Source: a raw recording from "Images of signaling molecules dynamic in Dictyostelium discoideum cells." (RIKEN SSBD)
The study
The authors film starved Dictyostelium amoebae by confocal microscopy to compare where and when two chemotaxis signals, soluble guanylyl cyclase (sGC, which makes cGMP) and the lipid PIP3, appear at the cell membrane. Across the collection, cells migrate spontaneously or receive cAMP as a micropipette gradient, a uniform step or brief pulses.

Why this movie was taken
It is the micropipette-gradient case. Wild-type AX2 cells, starved 5-7 h, are on glass; a pipette holding 40 nM cAMP enters from the right and is already present in frame 1. The experimenter moves it at some times and holds it still at others (times not logged). Four panels show one field: top left, PHPKB-GFP (green, PIP3 reporter); top right, sGCN-Halo-TMR (magenta, N-terminal localisation region of sGC); bottom left, merge; bottom right, transmitted light with the pipette. Channel identities are inferred. Single plane, about 0.25 µm per pixel (inferred), 216 frames 5 s apart, nominally 0-1075 s. Two acquisitions are joined between frames 103 and 104; any pause is unrecorded. Lightly smoothed, fixed contrast, no bleach or drift correction.

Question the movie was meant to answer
Where and when do the sGC and PIP3 reporters appear at the membrane of cells in a cAMP gradient, and how do their locations relate to each other and to the pipette position?

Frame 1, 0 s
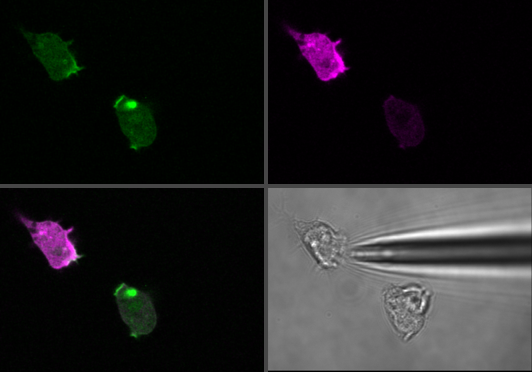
Starved Dictyostelium amoebae chemotax by reading extracellular cAMP through G-protein-coupled receptors spread over their surface. In other work, receptor activation drives Ras and PI3K to make PIP3, which recruits PH-domain proteins and promotes actin-driven protrusion, while soluble guanylyl cyclase makes cGMP, which supports myosin II at the rear and sides. Guanylyl cyclase also moves to the leading edge through its N-terminal region. Here PHPKB-GFP reports PIP3 and sGCN reports where the cyclase docks, not how much cGMP it makes. Moving the cAMP pipette tests whether both signals follow the gradient together.

The cells are already responding. The cell at the pipette tip is polarised, with a thin tail pointing away and small projections on the side facing the source. PIP3 reporter lines that front, and sGCN is also enriched there, giving overlap in the merge, although its cytosolic level is high. The second cell has PIP3 reporter on a curved edge roughly facing the tip, an intense spot just inside it, and a smaller patch at the opposite end. The spot may be a macropinocytic cup or a folded ruffle, so not all PIP3 need be gradient-driven. This cell's sGCN is dim, probably from low expression or labelling, so weak recruitment could be missed.

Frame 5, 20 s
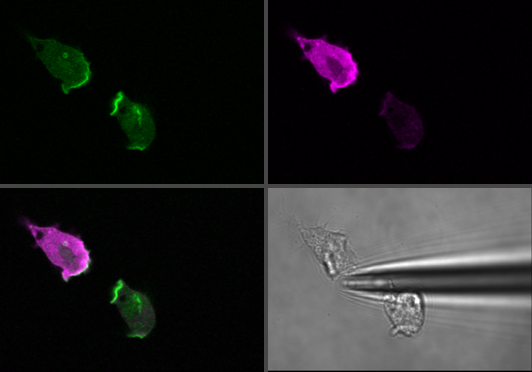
The cell nearest the pipette keeps its existing polarity and steers its front as the cAMP source moves past it, away from its upper side. Its front advances while the tail stays behind. The PIP3 reporter edge breaks into pointed projections by 10 s, then smooths into an arc ending in a small lobe near the tip at 20 s. PI3K activity is probably being renewed along an already sensitive front. sGCN follows the same margin, but its bright cytosol obscures any lag. The sGCN-poor area inside is probably the nucleus.

In the second cell, the internal PIP3 patch swells at 5 s, collapses into a bar by 10 s and fragments by 20 s. This favours a closing cup or folding ruffle over a stable gradient-facing front. PIP3 persists at the tip-facing edge and widens again at the opposite end, where a ruffle appears in transmitted light. Faint sGCN lines both ends, so competing fronts may recruit both reporters.

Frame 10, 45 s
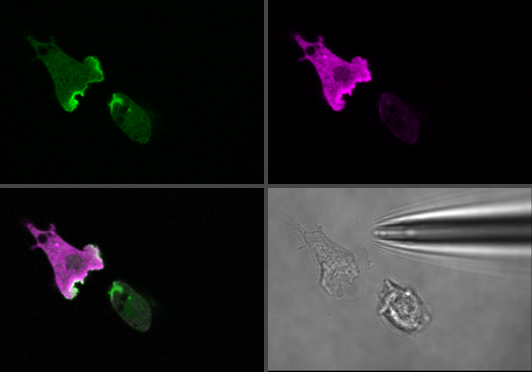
The cell nearest the pipette redirects by adding a new front before giving up the old one. Its small lobe lengthens toward the cAMP source until about 30 s, then stalls and widens once the pipette has pulled back and begun moving toward the other flank. From 35 s a second pseudopod grows from that flank, and by 45 s it is a broad lobe reaching toward the relocated tip. PIP3 reporter lines both, so the old front probably has local positive feedback that outlasts its favourable gradient. sGCN is enriched in both lobes too, with no lag resolvable against its bright cytosol.

The second cell settles its two-ended competition: PIP3 at the end away from the source persists to 30 s and is gone by 35 s, with faint sGCN fading there as well, while the tip-facing end stays PIP3-rich. A PIP3-lined ring appears inside at 40 s and is reduced to a spot by 45 s, as expected for a young macropinosome losing PIP3. This strengthens the earlier cup interpretation.

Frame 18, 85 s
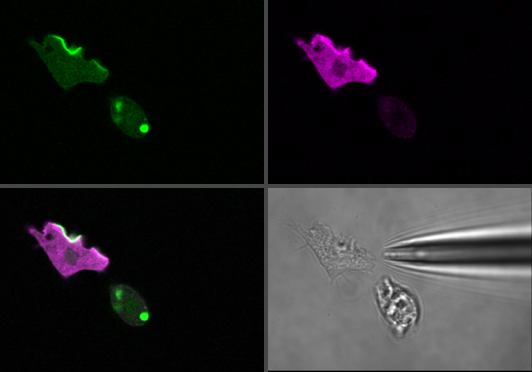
The cell nearest the pipette completes its switch of fronts and then spreads the new one along its flank. PIP3 reporter persists in the old lobe at 50 s and is gone by 60 s, and the lobe is mostly pulled in by 85 s. As the cAMP source moves over the flank, PIP3 extends toward the tail base by 70 s, so membrane near the rear can still respond. It then breaks into two curved fronts. At 85 s the tip has jumped beside the forward lobe, but the tailward arc remains brighter, so PIP3 lags the source. sGCN also edges the flank, yet stays bright in the old lobe after PIP3 leaves, perhaps through cortical retention or simply lobe thickness.

The second cell's competition was not settled: at 50-60 s a second, source-side ruffled edge recruits PIP3 reporter and faint sGCN, fading by 70 s. An intense PIP3 spot follows at its far end, with at most a faint sGCN rim at 75 s, possibly another macropinocytic cup or vesicle. By 85 s another PIP3 body forms inside the neighbour-side end, and this one is enriched in sGCN, so it is probably a cup still carrying both reporters.

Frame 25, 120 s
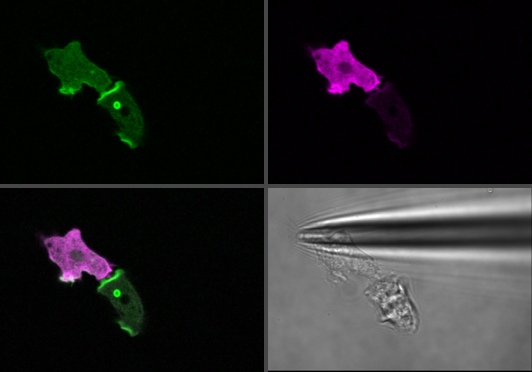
The cell nearest the pipette flips its front to the opposite flank, following the cAMP source as it moves between the two cells and then under that side. PIP3 on the old flank narrows to a compact but still strong patch at 95-105 s and is gone by 115 s. Meanwhile PIP3 appears on the forward lobe's opposite edge from 100-105 s, as the tip arrives there, and by 110 s it lines that previously PIP3-free flank, so this membrane was excitable too. Old and new fronts therefore coexist for about 10 s. At 120 s the tip is beside the tail, but PIP3 sits on a new lobe farther back along this flank, again probably lagging. sGCN is enriched there as well, yet stays bright in the forward lobe as PIP3 leaves it.

The second cell builds a broad PIP3 front toward its neighbour from 95 s, which outlasts the source's departure. Feedback, or cAMP from the neighbour, could sustain it. Its far-end spot fades by 115 s, then a ruffle there recruits PIP3 and faint sGCN at 120 s. The internal PIP3 body shows the two reporters parting in the other direction: sGCN rings it at 90-95 s, at about 2.7 times the cell's typical level, and is gone by 105 s while PIP3 is undiminished. The body is a small PIP3 ring by 120 s, as expected of a macropinosome that has closed and probably shed its cortical coat.

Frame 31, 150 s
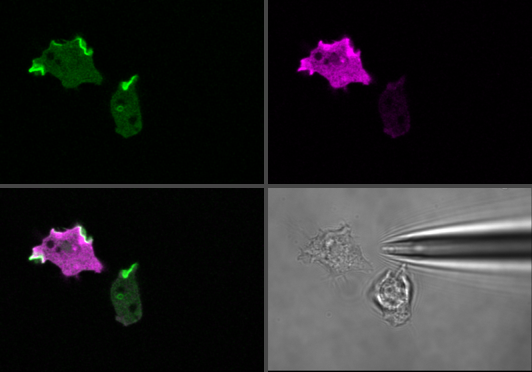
The cell nearest the pipette turns its former tail into a front, showing that even the rear is not locked. PIP3 lines the tail end by 125 s, just after the cAMP source passed there, and drains from the lobe on the far flank by 135 s. The tail front persists although the source has moved away. With the source stationary off the opposite flank from 130 to 140 s, PIP3 appears there weakly at 140 s and clearly at 145 s, consistent with a delayed response. By 150 s the cell has two fronts, but none at its pointed old leading end, although the tip now lies close by. sGCN is enriched at both fronts, yet also stays bright at that PIP3-free end.

The second cell withdraws from its neighbour and narrows its broad front into a PIP3-rich projection toward the approaching source. PIP3 at its far end is gone by 150 s, while faint sGCN remains. Its internal ring is dimmer, probably a macropinosome losing PIP3.

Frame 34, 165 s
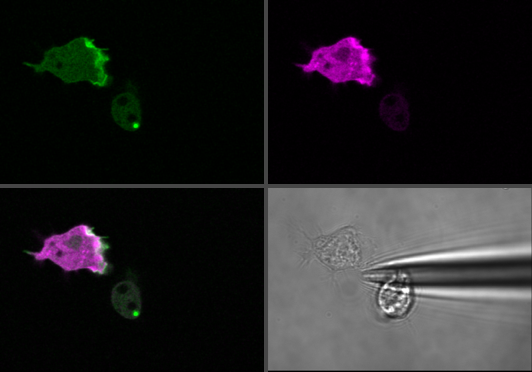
The cell nearest the pipette resolves its two fronts in favour of the one facing the cAMP source. PIP3 reporter at the old tail weakens and is gone by 160 s, and that end narrows to a thin tail by 165 s, probably under rear contraction. Meanwhile PIP3 spreads along the source-facing edge. As the tip moves in beside the pointed end that lacked PIP3 at 150 s, that end also recruits it, merging into one broad, spiky front. sGCN is enriched along the same margin by 160 s, but again lingers at the losing end after PIP3 has gone.

The second cell rounds up and loses PIP3 from its source-facing projection by 160 s, as the pipette comes to overlie it. The projection also blurs, so it may have left the focal plane or been disturbed by contact. A compact PIP3 spot intensifies at the opposite end without visible sGCN, more like another macropinocytic cup or vesicle than a front. The internal ring is no longer visible.

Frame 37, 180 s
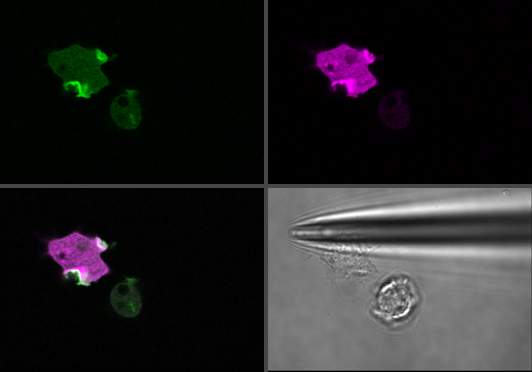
The cell nearest the pipette splits its broad front into two competing lobes and steers the one beside the cAMP source. By 170 s PIP3 reporter has gone from the middle of the margin, which becomes a notch. As the tip sweeps under the cell, PIP3 in the lower lobe shifts to its tailward side by 175 s, then lines a deep concave edge at 180 s, which may be a macropinocytic cup. The opposite lobe persists as a compact PIP3 patch. By 180 s the tip lies beyond the retracted old tail, but PIP3 has not appeared there, again consistent with lag. sGCN is enriched in both lobes with PIP3, and the two reporters overlap there.

The second cell's end spot is gone by 175 s. A weaker spot lies deeper inside, then scattered puncta at 180 s, perhaps an internalised vesicle breaking up. Once the pipette leaves, its neighbour-side projection comes back into view with PIP3 and faint sGCN, favouring displacement from focus over simple retraction.

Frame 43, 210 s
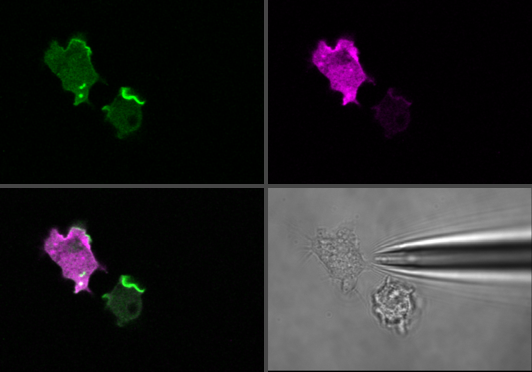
The cell nearest the pipette dismantles both competing fronts and builds a new one where the cAMP source had been. PIP3 reporter leaves the compact patch on the lobe opposite the concave edge by 185-190 s. The concave edge closes into an internal bar by 190 s and then bright spots from 195-200 s, supporting the macropinocytic-cup reading. The lobe beside it stretches briefly toward the second cell, then shortens and loses most rim PIP3, while sGCN stays bright there. From 200 s projections form on the source-swept side, weakly PIP3-positive at 205 s and clearly lined at 210 s, with sGCN enriched. The tip reaches the upper part of the neighbouring flank at 205 s and its lower part at 210 s; PIP3 has only begun to spread down from the new front, so the lag persists.

The second cell starts a strong PIP3 front at 185-190 s, before the tip approaches. Its neighbour-side projection becomes a broad, curved edge lined by faint sGCN, lasting through 210 s. A smaller PIP3-positive ruffle joins from 200 s. Intrinsic excitability or a distant gradient could have started this front, with the approaching source then helping sustain it.

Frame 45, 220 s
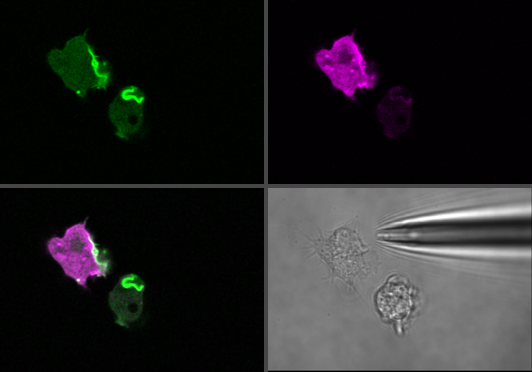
The cell nearest the pipette now recruits PIP3 reporter to the flank beside the cAMP source, most of which was bare at 210 s. PIP3 runs along the whole flank by 215 s, one or two frames (5-10 s) after the source arrived there. By 220 s the signal has faded from the front at the cell's end and is concentrated in a spreading, ruffled lobe on the lower flank, although the tip has already moved toward the upper flank. The front again follows recent exposure, probably with local feedback and inhibition of the older front. sGCN lines the same flank and overlaps PIP3 in the lobe, but remains bright at PIP3-poor ends. The macropinosome-like spots shrink to one small, dim spot.

The second cell folds its broad front into an S-shaped PIP3 ribbon, with dimmer cell material beyond it by 220 s, most consistent with a macropinocytic cup or overlapping ruffle. Faint sGCN follows the ribbon, unlike most of the compact spots earlier. Its smaller neighbour-side ruffle is gone, while a weak PIP3 patch with faint sGCN appears at the far end.

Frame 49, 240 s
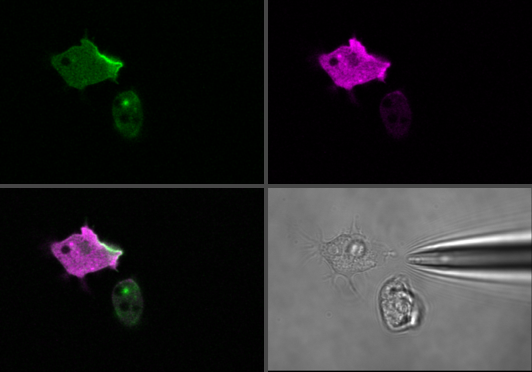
The cell nearest the pipette consolidates its flank into one front aimed at the cAMP source. Rather than starting elsewhere, PIP3 reporter persists on this recently exposed membrane while the tip shifts and draws back. By 230 s a thin PIP3-lined projection reaches toward the tip, and by 240 s it has broadened into a pointed lobe joined to the upper corner by a smooth arc. sGCN enters the projection with PIP3, but is also bright at the corner, where PIP3 has weakened by 240 s. A round void excluding both reporters appears toward the rear by 230 s, probably a vacuole.

The second cell collapses its S-shaped ribbon into a compact PIP3 body by 225 s, which shrinks from 235 s to a dim spot. sGCN is still bright around the body at 225-230 s but no longer marks it at 240 s, supporting cup closure followed by loss of sGCN. Far-end PIP3 edges, one with faint sGCN, peak at 225 s and are gone by 235 s. Despite the nearby source, this smooth, oval cell now has only a faint neighbour-side edge in the focal plane. Transmitted light shows a folded ridge on its far side, so it may be partly lifted from this plane rather than simply refractory.

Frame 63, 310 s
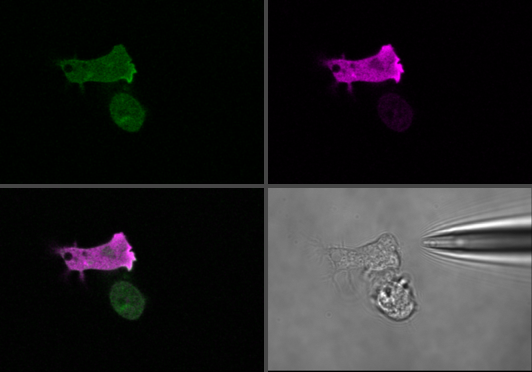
The cell nearest the pipette settles into one polarity axis and crawls toward the cAMP source, with its narrowed rear following, probably under contraction. PIP3 reporter ruffles at 250 s, then spreads into a broad source-facing arc by 265 s. At 270 s the pipette draws back, roughly doubling its distance from the front to about 9 µm, then stays nearly still. PIP3 shrinks to one corner by 280-285 s and is almost gone at 300 s, then a weaker, spiky front returns by 310 s. The weaker stimulus could have started this dip, but PIP3 returns without another approach by the pipette, so partial adaptation or intrinsic cycles of excitation probably contribute. sGCN is still enriched along the front at 300 s, so its localisation does not require high local PIP3.

The second cell regains a neighbour-side PIP3 edge by 250 s, so its quiet state was brief. This edge becomes concave at 265 s and a compact patch with internal rings at 275 s, suggesting macropinocytosis. A source-side PIP3 ruffle appears at 285 s, but the cell is smooth and frontless in this plane by 310 s.

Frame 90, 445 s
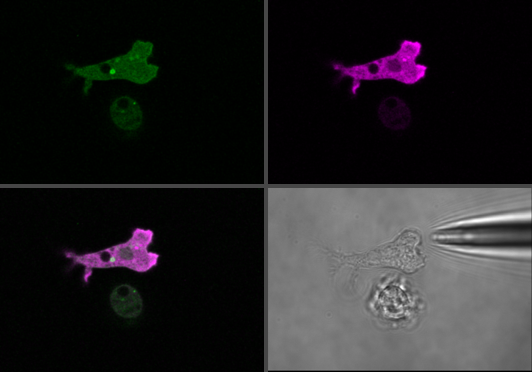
The cell nearest the pipette keeps its polarity toward the nearly stationary cAMP source, which is drawn back only once, by about 5 µm at 365 s, and crawls forward, but its PIP3 activity remains episodic. From 320 s a ruffle on the neighbour-side flank carries strong PIP3 reporter and sGCN; it loses the PIP3 by 350 s and is mostly pulled in by 355 s, so even a settled axis allows brief off-axis excitation. PIP3 then returns at the source-facing corner, intense by 380 s, and lines a deep concavity at 400 s. Small PIP3-positive vesicles lie just inside it from 405-410 s, but the concavity itself does not close: its rim PIP3 fades by 420 s and it stays open as the notch of a forked front. Small macropinosomes may have pinched from its base, as growing cells can do while a cup stays open [PMC7614961]. sGCN edge enrichment also nearly vanishes at about 420 s, then returns at both fork tips by 430-445 s with little PIP3. The bright spot near the rear vacuole at 445 s may be one of these vesicles.

The second cell stays oval with dark vacuoles and no lasting PIP3 front. Transmitted light shows it rounding by 420 s, then a ruffled skirt beyond the fluorescent outline at 445 s, so it is probably partly detached, and activity outside this plane could be missed.

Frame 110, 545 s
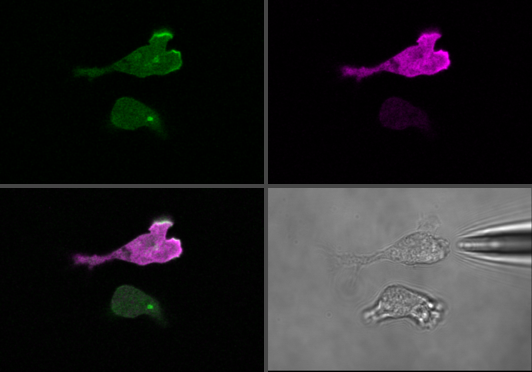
The cell nearest the pipette follows the cAMP source as it draws back, rebuilding its front between quiet spells. The open notch of its fork narrows to a slit by 460-470 s, with sGCN-rich lips and only thin PIP3, and is gone by 475 s, leaving a smooth, sGCN-rich arc with little PIP3 at 480 s. The front is spiky and PIP3-positive by 490-495 s. PIP3 next concentrates at the upper corner, where a thin off-axis lobe extends from about 510 s, while the source-facing lobe keeps sGCN with little PIP3. By 535-545 s that lobe regains a PIP3 rim and the off-axis one weakens, so the two fronts are competing. The spot beside the rear vacuole opens into a ring by 455 s, confirming a vesicle. Its roughly 85 s of labelling may reflect PI(3,4)P2, which rises after cups close in growing cells [PMC7614961] and which PKB PH domains are thought to bind as well. A second, probably new macropinosome appears at 510 s.

The second cell reactivates from 460 s, forming three PIP3-rich ruffles facing different directions by 485 s, with faint sGCN. This looks like undirected excitability. One ruffle folds into a PIP3 body that sGCN still rings at 500 s, as expected of a cup. All fade by 545 s, leaving a PIP3 spot, while transmitted light shows the cell elongated, with folded ends mostly outside the confocal plane.

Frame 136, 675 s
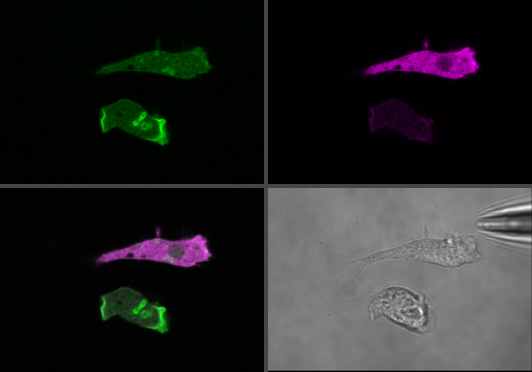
The cell nearest the pipette ends its competition by absorbing the off-axis lobe, then steers as the cAMP source moves. That lobe loses PIP3 by 550-555 s; the thin sGCN-positive spike later on the flank stays put while the cell crawls past, so it is probably a retraction fibre from it. At 590 s, with the tip nearer the neighbour side, PIP3 reporter marks both front corners and the front bends that way. After the tip returns upward, PIP3 favours the upper side by 610-615 s. The source then swings past the neighbour-side corner at 620-625 s and PIP3 follows to that corner, where it is still present at 630 s, after the source has been withdrawn to about 11 µm. Rim PIP3 falls almost to background by 640 s and stays low, with brief weak patches, through 675 s, although the tip has come back to about 3 µm. Lag or refractoriness could explain this. sGCN persists along the broad front to about 665-670 s but is fading by 675 s.

The second cell folds an intense PIP3 edge at 590 s into a closed loop around a dark lumen at 610 s, then a bright disc by 630 s, where transmitted light shows a large vacuole: strong evidence for macropinocytic closure. sGCN lines the loop at 610-615 s and is weak around the disc by 630 s. By 675 s the cell is more spread, with bar- and ring-shaped PIP3 bodies inside and PIP3 fronts with faint sGCN at opposite ends, so its activity remains poorly aligned with the gradient.

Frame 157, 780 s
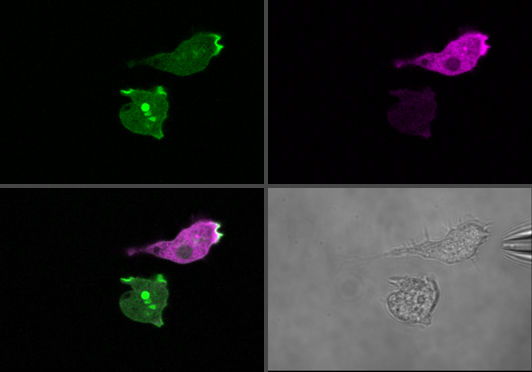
The cell nearest the pipette ends its quiet spell and again steers by shifting PIP3 around its front. A small PIP3 patch with little sGCN enrichment flickers at the upper corner at 685 s, when the cAMP source still lies on that side. Both reporters are nearly absent from the front in this plane at 690-695 s, just after the source swings toward the neighbour-side corner. Both then reappear together on a new lobe there from 700 s, which is strongly PIP3-lined by 710 s. The source moves to the upper side by 725 s, yet PIP3, after briefly spanning the front and its upper corner at 730 s, contracts to the lower corner at 735-745 s. It spreads along the upper flank only from 750 s, about 25 s after the source arrived, and holds it by 760 s. By 780 s a forked, concave front has both reporters. Competition between patches probably delays reorientation.

The second cell's internal PIP3 bodies open into dark-centred rings by 690-710 s and dwindle to puncta by 730 s, as expected of maturing macropinosomes. Its source-side front fades, and a neighbour-side PIP3 edge from 710 s curls into a loop by 725-730 s. sGCN lines this loop while it closes at 730-735 s. The resulting PIP3 disc moves inward from 740 s and lies deep in the cell by 765 s, bright in PIP3 but without sGCN. The cell gathers on that side, which also broadly faces the source, so guidance and spontaneous excitability cannot be separated.

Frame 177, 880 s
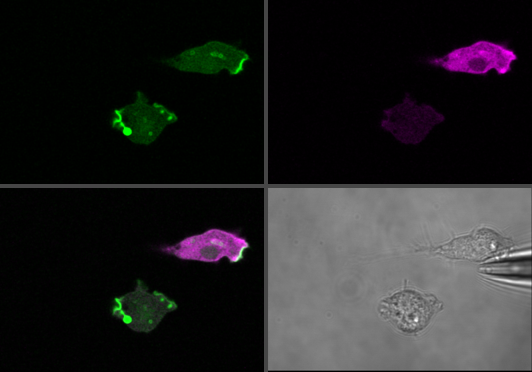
The cell nearest the pipette swings its front toward the neighbour side and back, again trailing the cAMP source. At 795 s, with the tip at its lower corner, PIP3 reporter spans the concave front; by 815 s it caps a neighbour-side lobe although the source has already withdrawn upward. That lobe loses PIP3 by 830 s, and a clear PIP3 arc returns on the source-facing front at 835-840 s. The arc does not last: PIP3 is nearly gone at 850 s and flickers weakly at 860 s, with the source still nearby. A strong front returns from 870-875 s as the tip comes within about 1-2 µm of the lower corner, and persists at 880 s. sGCN stays along the front through the weak-PIP3 period. The rear vacuole swells from 795 s to about 845 s, is small or blurred at 850 s, reappears by 860 s and is gone by 875-880 s, probably a contractile vacuole filling and discharging, although leaving the focal plane would look similar.

The second cell shifts its activity to the end away from its neighbour, where an intense PIP3 edge from 785 to 830 s carries only faint sGCN. It fades by 845 s, while the internal disc gives way to puncta. By 880 s a folded PIP3 ribbon ending in a disc faces away from the source, opposite a weaker source-side front, favouring spontaneous macropinocytic excitability over guidance.

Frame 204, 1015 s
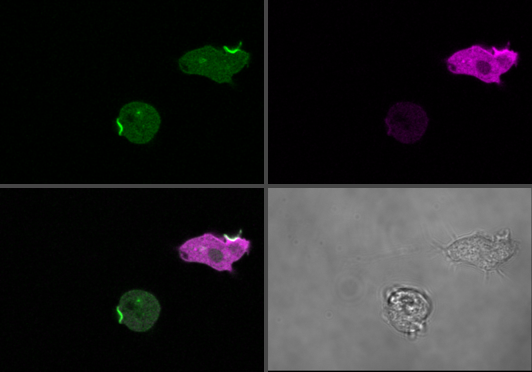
The cell nearest the pipette reverses its active flank as the cAMP source circles it, then keeps a front after the pipette leaves view. At 900 s, with the tip under the neighbour-side flank, PIP3 reporter lines ruffles there and is gone from the previous front. These ruffles lose PIP3 by 915 s. sGCN lingers on them a frame or two longer, then its edge enrichment is also almost gone by 925 s, so the cell passes through a state with neither reporter at its edge in this plane. The source has been over the upper rear since about 905-910 s, yet PIP3 appears on a small projection there only at 930 s. By 940-950 s two PIP3-rich lobes with sGCN fill that flank, though the tip has already moved toward the old leading end. That end recruits PIP3 by 965-970 s and outcompetes the upper lobe by 975-980 s. The source next sits off the upper side of the leading end from 985 s until it leaves view after 1010 s. PIP3 fades from the lower side by 995 s and reappears on the upper side from 1005 s, about 20 s after the source arrived there. At 1015 s both reporters line a concave, probably cup-like edge on that side, which residual cAMP or local feedback may sustain.

The second cell loses its opposing fronts by 925 s and rounds, leaving internal puncta. A new PIP3 edge with faint sGCN spreads on its source-opposite side by 990 s and persists in shorter form at 1015 s, again favouring undirected activity.

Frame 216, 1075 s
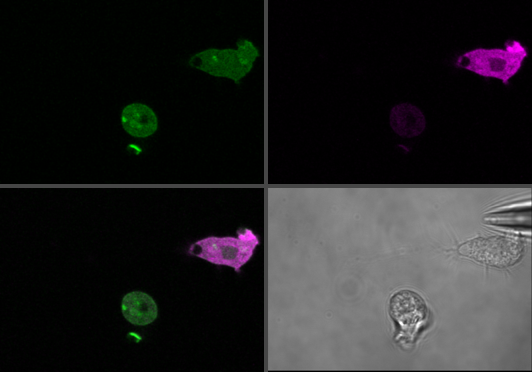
The cell nearest the pipette sweeps its front from one side of the leading end to the other, again behind the cAMP source. Its upper, concave edge thins to a bridge at 1025 s and loses PIP3 reporter by 1030 s, leaving two internal spots by 1035 s, consistent with cup closure. With the source back at the leading end and moving toward the neighbour side, PIP3 spans a spiky front, then folds at the lower corner at 1040-1045 s. It lingers there at 1055 s, after the source has reappeared above, and is gone from that corner by 1065 s. A lobe then rises beside the tip: at 1070 s it shows as a small patch carrying both reporters and separate from the body in this plane, and at 1075 s it is rich in sGCN with almost no PIP3 rim. The protrusion therefore does not need strong PIP3 at every moment, although part of it lies above the focal plane and its PIP3 could be missed. The rear vacuole is small but visible again, consistent with contractile-vacuole refilling.

The second cell loses its source-opposite edge by 1030-1035 s. An apparently detached PIP3 ribbon with faint sGCN then comes and goes within its folded lower end, continuous with the body in transmitted light. This confirms that one plane misses some fronts; the activity remains poorly aligned with the source.

